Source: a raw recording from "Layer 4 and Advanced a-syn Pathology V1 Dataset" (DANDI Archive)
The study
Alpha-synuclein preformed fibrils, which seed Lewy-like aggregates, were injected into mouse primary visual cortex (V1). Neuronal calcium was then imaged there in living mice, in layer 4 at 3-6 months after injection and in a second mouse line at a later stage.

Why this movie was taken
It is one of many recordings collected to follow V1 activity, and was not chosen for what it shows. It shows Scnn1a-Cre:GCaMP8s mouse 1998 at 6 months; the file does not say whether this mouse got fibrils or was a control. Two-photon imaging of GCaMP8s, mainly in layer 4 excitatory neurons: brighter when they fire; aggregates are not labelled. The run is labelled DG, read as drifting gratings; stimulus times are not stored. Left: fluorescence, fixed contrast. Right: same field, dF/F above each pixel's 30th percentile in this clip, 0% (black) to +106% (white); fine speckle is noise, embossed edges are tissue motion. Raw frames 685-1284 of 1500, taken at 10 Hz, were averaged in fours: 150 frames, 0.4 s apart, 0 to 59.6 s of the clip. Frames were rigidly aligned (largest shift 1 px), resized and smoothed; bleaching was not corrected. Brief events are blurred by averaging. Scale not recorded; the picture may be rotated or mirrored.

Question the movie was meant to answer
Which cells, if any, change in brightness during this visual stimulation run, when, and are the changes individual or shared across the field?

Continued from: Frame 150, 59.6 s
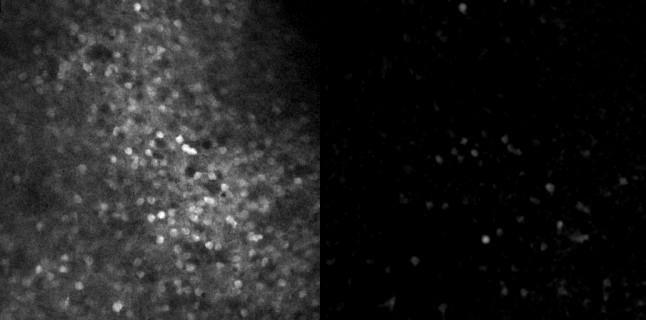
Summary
Layer 4 excitatory neurons combine thalamic input with recurrent cortical input. When they spike, calcium enters and binds GCaMP8s; the soma brightens, then dims as calcium is cleared. Here, sparse activity at 0.0 s gave way to shared neuropil rises cresting near 2.4, 6, 10.4, 14, 17, 22, 26, 30, 33, 42.6, 46, 49.6, 55 and 57.6 s, with a weak one near 38 s. Near-silence separated many of them (8.4–8.8, 12.4, 15.2, 19.6, 28.8, 36.0, 40.4, 44.4, 48.0, 52.4, 56.4 s). The spacing averaged 4.0 s throughout.

Each rise carried a partly new, scattered set of neurons. Some led the neuropil (4.4, 20.4, 31.6 s), others fired late in it (22.8, 42.8 s), and most faded over 1–2 s. A few lasted much longer: a lower-band neuron from about 22 s until dimming at 34.8 s, and a lower neuron from 49.2 to 58.4 s. The clip ended nearly quiet. Regularly repeated gratings probably recruited these sets, but arousal and spontaneous activity also contribute or remain possible.

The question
Many scattered neurons clearly change, in two ways. Individually timed changes are the most secure: isolated left-edge and lower-right cells at 10.4 s, a neuron right of the band and a lower-edge neuron at 23.2 s, and the lower-edge neuron again at 43.2 s, the last two with neuropil only weakly raised. Shared changes also occur, as in the raised neuropil at 10.4 s, absent at 0.0 and 59.6 s. In layer 2/3, gratings drive neuropil more reliably than somata (PMC5519560), so such a signal is expected. Tissue movement probably inflated some rises (16.4, 42.4, 49.6 s). The abrupt drops at 10.8, 43.2 and 50.0 s are still compatible with GCaMP8s, whose signal halves in about 200 ms in mouse brain (PMC10060165). Without stimulus times, no change can be assigned to a grating, and no alpha-synuclein effect can be inferred.

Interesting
The population keeps a 4.0 s beat: about three-quarters of new somatic responses begin 0.8–2.0 s after each multiple of 4 s, and tissue shifts show no such period. Three other grating runs (two from this mouse, one from another) show about 4 s too; a fourth mouse's run and a spontaneous run from a fifth show none clearly. I am fairly confident this is the stimulus cycle; the stimulus log would settle it.

A lower-edge neuron often steps up late in that cycle or in its quiet part (20.0, 22.8, 27.2–28.4, 40.0, 42.8, 52.0 s), when few others start, though it also strengthens with the shared rise at 29.2 s. It could respond to stimulus offset or fire spontaneously. Confidence is low; aligning trials to stimulus times would test it.

Two neurons stay active for roughly 9–12 s across several shared rises. Broad tuning, hyperexcitability or slow calcium clearance could explain this. I am confident it is prolonged, not why. Targeted electrical recording would separate firing from clearance; comparing fibril and control mice, with aggregate staining afterwards, would test for pathology.

